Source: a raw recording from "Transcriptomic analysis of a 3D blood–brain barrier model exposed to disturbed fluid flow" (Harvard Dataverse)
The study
The authors build a bifurcating human vessel in a microfluidic device, lined with hCMEC/D3 brain endothelial cells and surrounded by smooth muscle cells and astrocytes in collagen-based hydrogel. They compare regions of disturbed and fully developed flow and test the role of lumican, a small proteoglycan, in the barrier.

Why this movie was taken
It is one of a set of permeability time-lapses, one per stage position, of lumican-knockdown vessels with or without lumican added to the gel. This is position 2 of 4; the file name indicates endothelial lumican siRNA, no added lumican. After 24 h of flow, the live vessel is perfused with 4 kDa FITC-dextran at 10 µL/min (assay inferred from channel and timing). Grey is widefield dextran fluorescence; cells are unlabelled. 21 frames about 30 s apart, 0 to 607 s; 4.88 µm per pixel, field 3.3 mm. The delay from dye start to first frame, the vessel, the flow region and the flow direction are unknown. Fixed contrast, gamma 0.8, binned 3x3, not registered: whole-field shifts are likely device or stage movement. Widefield light mixes depths.

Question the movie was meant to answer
How does dextran fluorescence inside and outside the lumen change over about 10 min, as a measure of barrier permeability?

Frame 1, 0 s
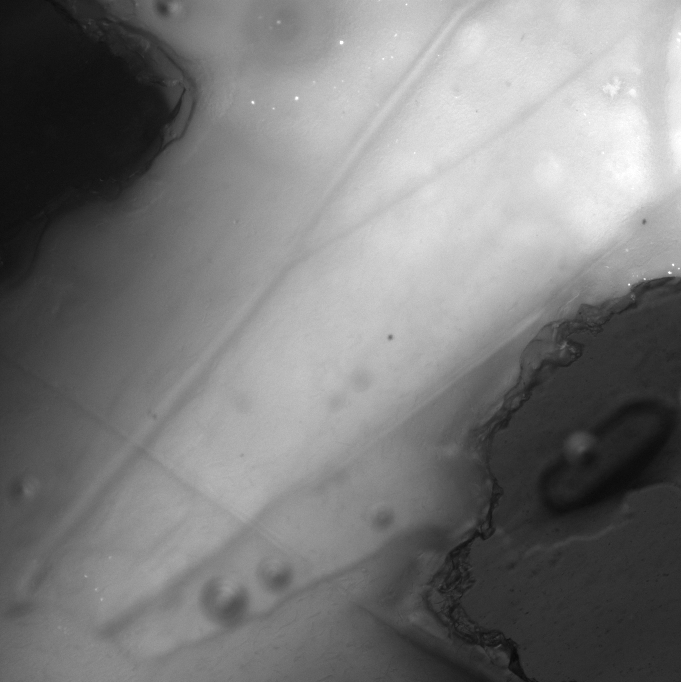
A monolayer of hCMEC/D3 brain endothelial cells lines this engineered vessel and separates flowing medium from a collagen-based gel holding smooth muscle cells and astrocytes. In brain endothelium generally, tight junctions of claudin-5, occludin and ZO-1 seal the clefts between cells, and mural cells and astrocytes reinforce them. The 4 kDa dextran is small and has no dedicated transporter, so it should cross mainly through those clefts and then diffuse through the gel, over a few hundred micrometres in 10 min. Here the endothelium has probably been depleted of lumican, a collagen-binding proteoglycan; the assay asks how readily this barrier passes tracer.

Dextran already fills what is probably the lumen, the broad diagonal band, and is brightest toward its upper end, where the diverging edges might mark a branch. The flanking matrix also glows, fading away from the band, so tracer may have crossed before recording began. Out-of-focus lumen light could add to this glow, so one frame cannot establish a leak. The dark areas beyond the ragged borders hold little tracer and are probably outside the continuous gel. Individual cells and junctions are invisible, so barrier function must be inferred from how matrix signal changes relative to the lumen.

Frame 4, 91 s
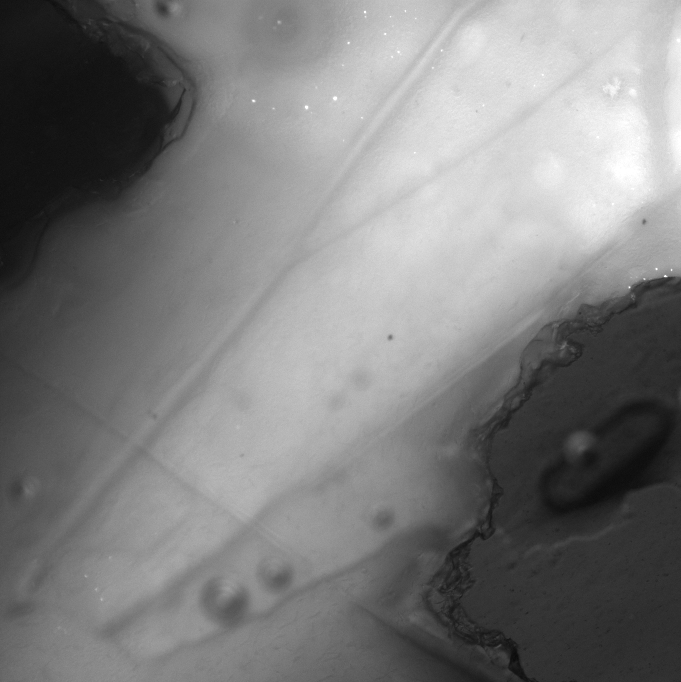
Dextran is already accumulating in the matrix faster than in the lumen, as expected if tracer is crossing the endothelium and spreading outward. Over 91 s the gel on the lower side, next to its ragged border, brightens by about 8% and the gel on the upper side by about 3 to 6%, whereas the mid-lumen gains only about 1%. The vessel is therefore probably loaded already, and neither lamp drift nor extra luminal dye, which should scale the signals together, explains the difference. The profile rises smoothly and its outer slope moves out by only some 30 to 50 µm, so a sharp front from a sudden breach is not apparent. Free 4 kDa dextran would typically spread 100 to 200 µm in this time.

Beyond the lumen's upper edge, a few bright particles, probably dye aggregates or debris, creep along; the brightest slows from about 5 to 1.5 µm/s, while a neighbour barely moves. A collagen gel should hold such particles, and perfused flow would probably carry them much faster, so they suggest a thin, nearly stagnant liquid layer there. I would therefore qualify the earlier note: some "matrix" signal may be dextran in this fluid, not tracer that crossed endothelial junctions.

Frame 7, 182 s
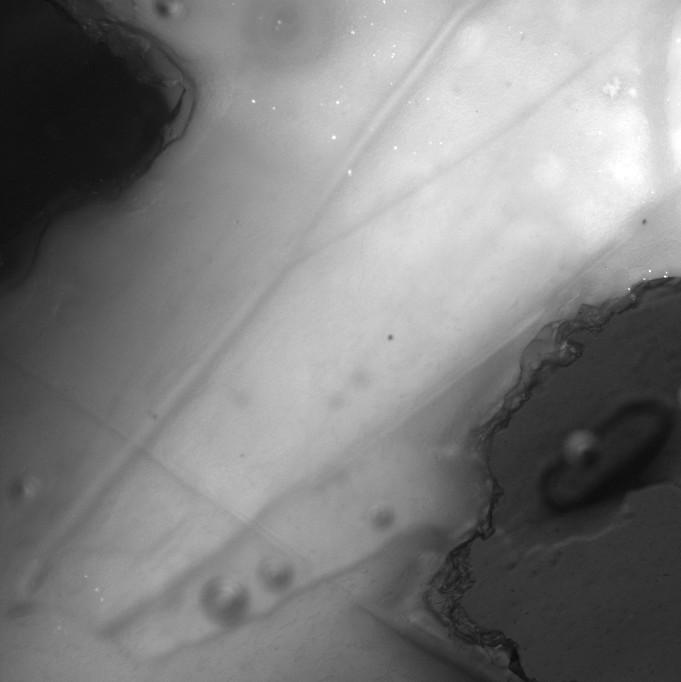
Matrix dextran keeps rising while the lumen stays almost level, which strengthens the case for continuing passage out of the vessel. By 182 s the gel by the lower border is about 15% brighter than at the start and the gel on the upper side about 6 to 11%, against about 2% in the mid-lumen. The gain is gradual and occurs on both sides, which fits tracer crossing many junctions along the wall, then diffusing, better than a single hole. Dye reaching the gel by another route, such as a liquid layer or a loose gel margin, could contribute.

The liquid near the lumen's upper edge is still moving: several particles shift or newly appear, some now overlying that edge and the wedge between the diverging edges. Two nearby particles and a small group at the band's lower end stay put, and a compact triplet has settled near the edge since about 121 to 152 s. The two brightest movers speed up in the last interval, to roughly 4 to 5 and 10 to 11 µm/s, though 30 s gaps make their identity uncertain, so the earlier slowing was not a steady trend. Perfused luminal fluid should carry particles out of view between frames. These more likely ride a weak current in a liquid layer overlapping the vessel in projection, with the others stuck. Crossing the edge in this image therefore does not show passage through the endothelium.

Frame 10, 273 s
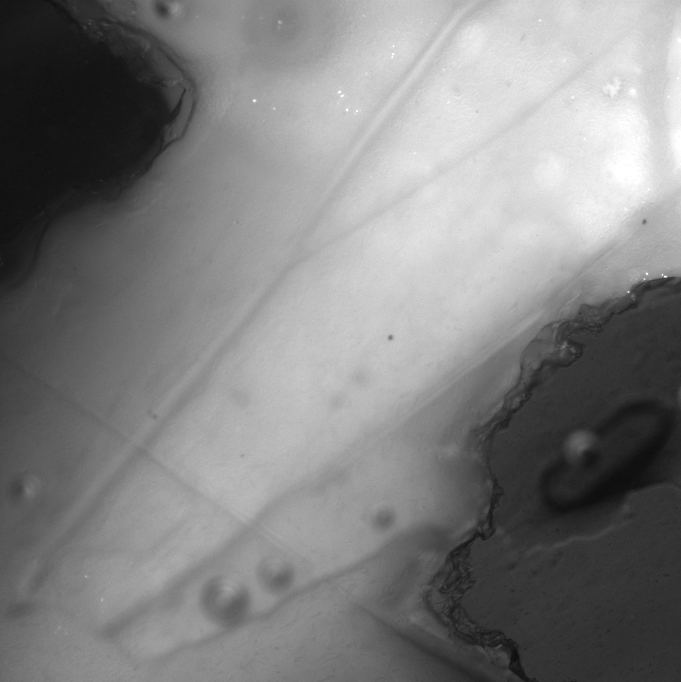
Perfusate is moving through the vessel, and the frames now show it directly. At 212 s one bright particle drew a roughly 1.3 to 1.4 mm streak within the lumen, nearly parallel to its upper edge, and was gone 30 s later. With a 1 s exposure it must have moved at about 1.3 mm/s or faster, several times the roughly 0.3 mm/s mean expected for 10 µL/min in a round vessel 0.8 mm wide. The lumen is therefore probably shallower than it is wide, or this caught a pulse; one streak gives neither direction nor wall shear. A fainter long streak and a few much shorter ones nearer the edge fit slower fluid beside a wall or at another depth. This supports the earlier inference that the creeping particles beyond the edge lie outside the main stream. Several of those have left or regrouped, while the stuck ones remain.

Such flow replenishes luminal tracer, in keeping with a mid-lumen signal only about 3 to 4% above the start. Against that nearly constant source, the gel by the lower border has gained about 22% and the gel on the upper side about 9 to 17%. The growing ratio of matrix to lumen is what passage across the endothelium predicts, although projected light and dye entering from elsewhere still prevent calling all of it junctional.

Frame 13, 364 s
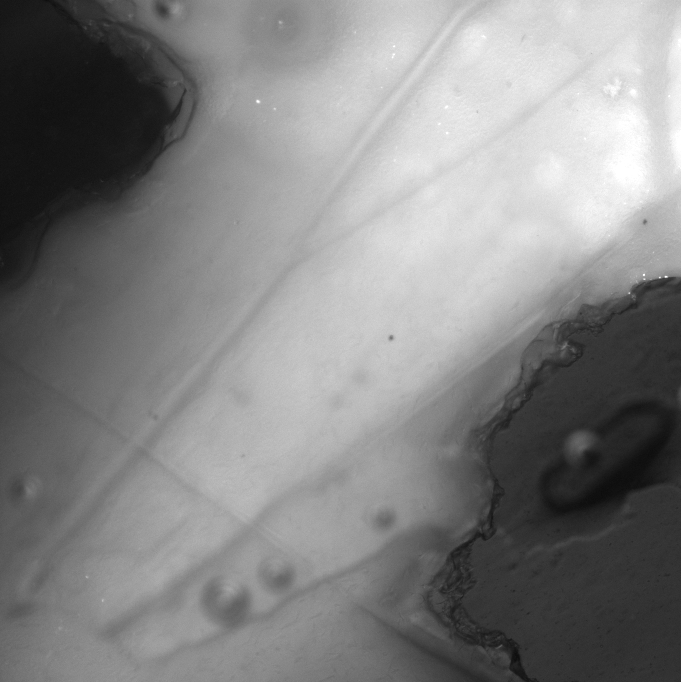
Dextran continues to build up outside the endothelium. By 364 s the gel by the lower border is about 28% brighter than at the start and the gel on the upper side about 11 to 21%, while the mid-lumen has gained only about 4%. The outer slope of the tracer gradient has moved outward by about 130 to 160 µm on each side, somewhat less than the 200 to 400 µm free 4 kDa dextran would typically spread in six minutes. A gradient that is filling while it spreads fits steady leakage through the wall followed by diffusion, rather than a profile already at equilibrium.

Liquid near the lumen's upper edge is moving unevenly. Two particles beyond it probably drifted about 150 µm by 304 s, then disappeared, and others now lie over the wedge. At 334 s a compact bright body, roughly 60 to 90 µm across, appeared beside that edge and was gone 30 s later. Its sharp outline suggests a dye-laden aggregate or debris rather than dextran escaping through a junctional gap, though one frame cannot prove this. Drift at a few µm/s should have left it in view, so my earlier "nearly stagnant" layer probably has faster, intermittent currents, unless the body was inside the vessel at another depth.

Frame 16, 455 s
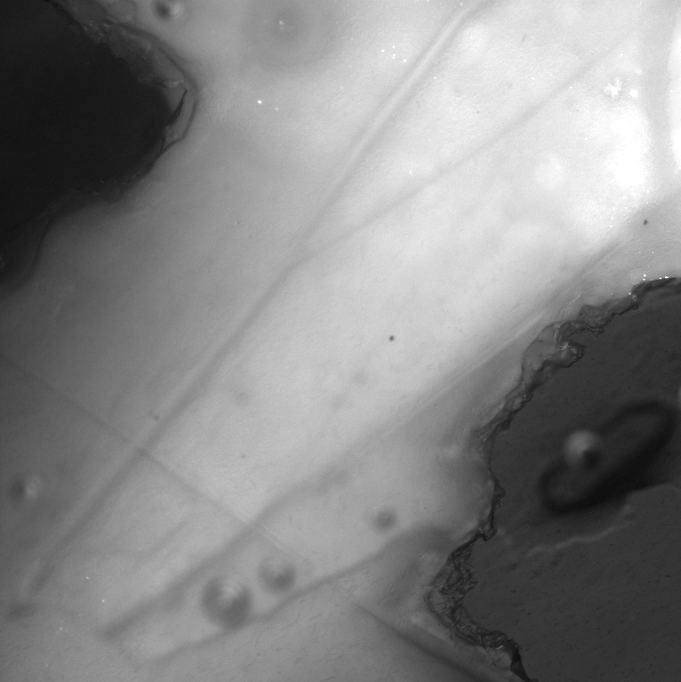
The matrix keeps gaining dextran relative to the lumen. After more than seven minutes the gel by the lower border is about 34% brighter than at the start and the gel on the upper side about 15 to 27%, against about 6% in the mid-lumen. The tracer does not pass the ragged lower border as a visible front, but it has been filling the gel up to that border throughout. The rise is smooth from frame to frame, which fits a steadily permeable endothelium better than a junctional opening at one moment. At 455 s the vessel's upper end also brightens by about 1% for a single frame, probably a brief change in the dye arriving from upstream.

Liquid near the lumen's upper edge keeps redistributing particles. Those lying over the wedge at 364 s have moved on, and two fresh ones now lie beside the triplet that has been stuck near the edge since early in the recording. The other stationary pair has crept only some 20 to 30 µm in all, slightly more than the whole field has shifted. Particle arrivals there give no evidence that anything crossed the endothelium; the slow, broad matrix gain is the relevant signal.

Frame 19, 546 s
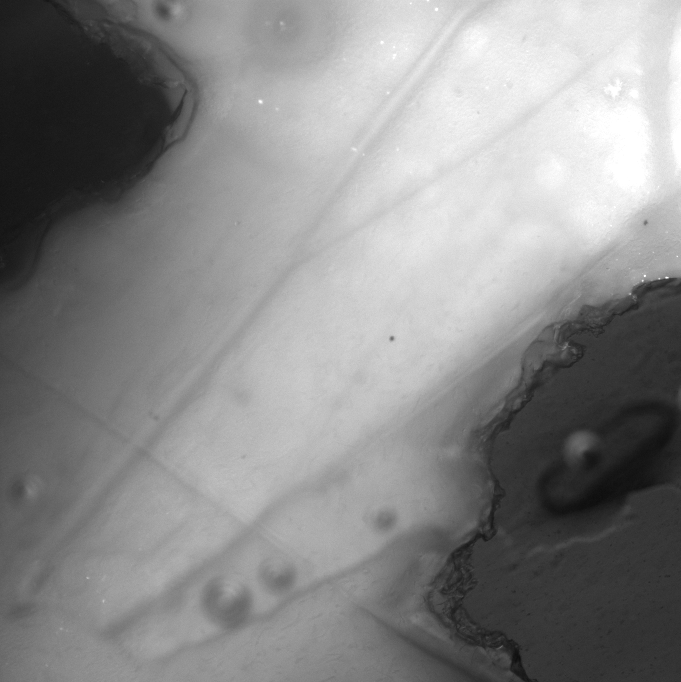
Dextran is still accumulating outside the endothelium after nine minutes, now with a different balance on the two sides. The gel by the lower border is about 40% brighter than at the start, although its gain per frame is somewhat slower than at first, as expected when the gradient driving diffusion flattens. The gel on the upper side has gained about 19 to 33% and is rising faster than before. The vessel's upper end and the wedge also brighten more quickly in this interval, while the mid-lumen has gained only about 7% in all. A little more dye arriving from upstream, or in the overlapping liquid, probably adds to the upper-side rise, so the lower side is the cleaner view of passage across the wall.

Liquid near the lumen's upper edge is again redistributing particles, while the triplet and the pair remain stuck. Between 486 and 516 s a bright particle moved closer to the edge, and by 546 s a pair sat on the edge farther down the vessel with another in the wedge. If these are the same particles, they moved at roughly 5 to 10 µm/s, toward the vessel's lower end like most of the others that could be followed, but 30 s gaps leave their identity uncertain. This is probably weak flow overlapping the vessel in projection, and says little about barrier permeability.

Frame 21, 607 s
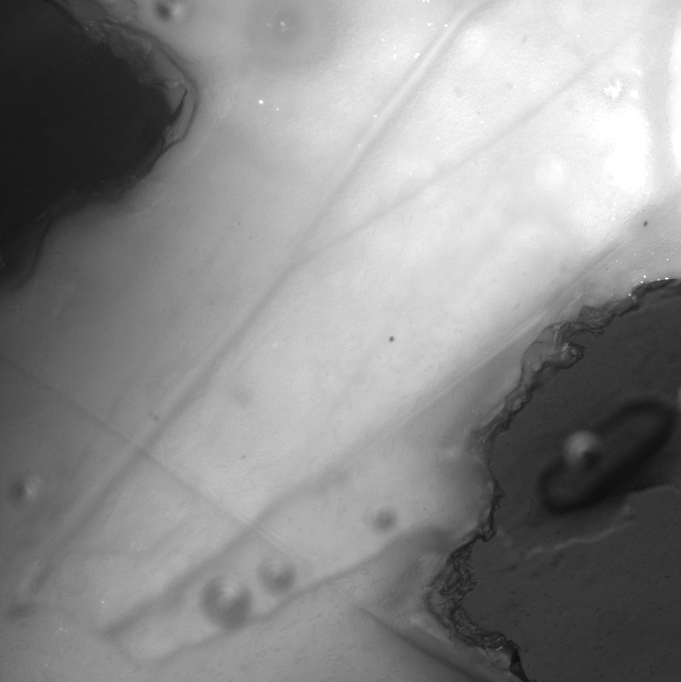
The endothelium ends the recording having let the matrix gain much more dextran than the lumen, in proportion. By 607 s the gel by the lower border is about 43% brighter than at 0 s and the gel on the upper side about 23 to 37%, against about 7 to 8% in the mid-lumen and 10% at its upper end. The outer slope of the tracer gradient has moved outward by about 220 µm on both sides, close to what diffusion allows in 10 min. Particles still drift: the pair on the lumen's upper edge is gone by 577 s, others sit along that edge by 607 s, and the stuck ones stay put.

If the band is the lumen, roughly 0.7 to 0.85 mm wide, and all the matrix gain crossed its wall, the apparent permeability would be on the order of 10⁻⁵ cm/s. That is near the 0.72 × 10⁻³ cm/min, or about 1.2 × 10⁻⁵ cm/s, reported for 4 kDa dextran across hCMEC/D3 monolayers under barrier-enhancing conditions [PMC3623852]. It is best read as a rough estimate, probably an upper limit, because out-of-focus light and dye in overlying liquid are included. The movie therefore fits ordinary, fairly leaky junctional passage rather than a sudden breach. Without a pre-dye frame or a control vessel, it cannot show whether lumican loss changed the barrier.

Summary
HCMEC/D3 endothelium, probably lumican-depleted, separates perfused dextran from collagen gel containing smooth muscle cells and astrocytes. Leakage should depend mainly on junctional clefts, which are only moderately tight in this line because claudin-5 is low [PMC7449095], with diffusion then spreading tracer through the gel. By 0 s dextran filled the probable lumen, and the flanking matrix already glowed. From 0 to 607 s the matrix brightened steadily on both sides, by about 23 to 43%, while the mid-lumen gained only 7 to 8%, and the outer slope of the gradient moved outward by about 220 µm. The gain was smooth, with no sharp front or sudden onset; it slowed slightly on the lower side and quickened late on the upper side. Rapid perfusion is shown by a 1.3 to 1.4 mm luminal streak at 212 s, or about 1.3 mm/s or faster for a 1 s exposure. Near the upper edge, other particles drifted at a few to about 10 µm/s, mostly toward the vessel's lower end, so slower liquid probably overlaps the vessel in projection; a pair and a triplet there stayed nearly fixed. Individual cells and junctions were never visible.

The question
Luminal dextran rises slightly and outside dextran rises several times more in proportion, so the movie supports continuing passage from vessel to matrix. Lamp drift or brighter luminal dye would scale both together and cannot explain it. If all the gain crossed the lumen wall, the apparent permeability is on the order of 10⁻⁵ cm/s, similar to about 1.2 × 10⁻⁵ cm/s reported for 4 kDa dextran across hCMEC/D3 monolayers [PMC3623852]. This is rough and probably an upper limit: out-of-focus lumen light, dye in overlying liquid and dye entering the gel by other routes may contribute, whereas bleaching would hide some gain. Only a small part of the uppermost lumen is clipped. Other vessels of this set, including two positions with added lumican, also show matrix gaining on lumen, so the rise alone is not a signature of lumican loss; that needs matched controls, a pre-dye frame and known geometry.

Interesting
First, two blurred dark patches in the mid-lumen lose about 70% of their contrast between 0 and 607 s, fastest near the end, while a third nearby stays almost unchanged. They might be small bubbles dissolving, or cell clumps detaching or admitting dye. The fading is clear, its cause is not. Phase contrast with a membrane or nuclear dye, then CD31 and ZO-1 staining, would show whether endothelium was affected.

Second, particles move unevenly beside the upper edge. This could mean a fluid gap where endothelium or gel has separated, which would bypass the barrier, or merely liquid above the device. The motion is clear, its depth is not. Confocal tracking of beads with labelled endothelium would locate it.

Third, the gel gains most well away from the wall, toward the lower border and corner, and least beside the lumen. An already loaded gradient spreading outward would do this, since gel near the wall is closest to the luminal level, but so would dye entering from a liquid layer or gel margin. Confocal sections with 4 kDa and 70 kDa dextrans together would separate junctional sieving, which should hold back the larger tracer more, from a bypass that passes both.

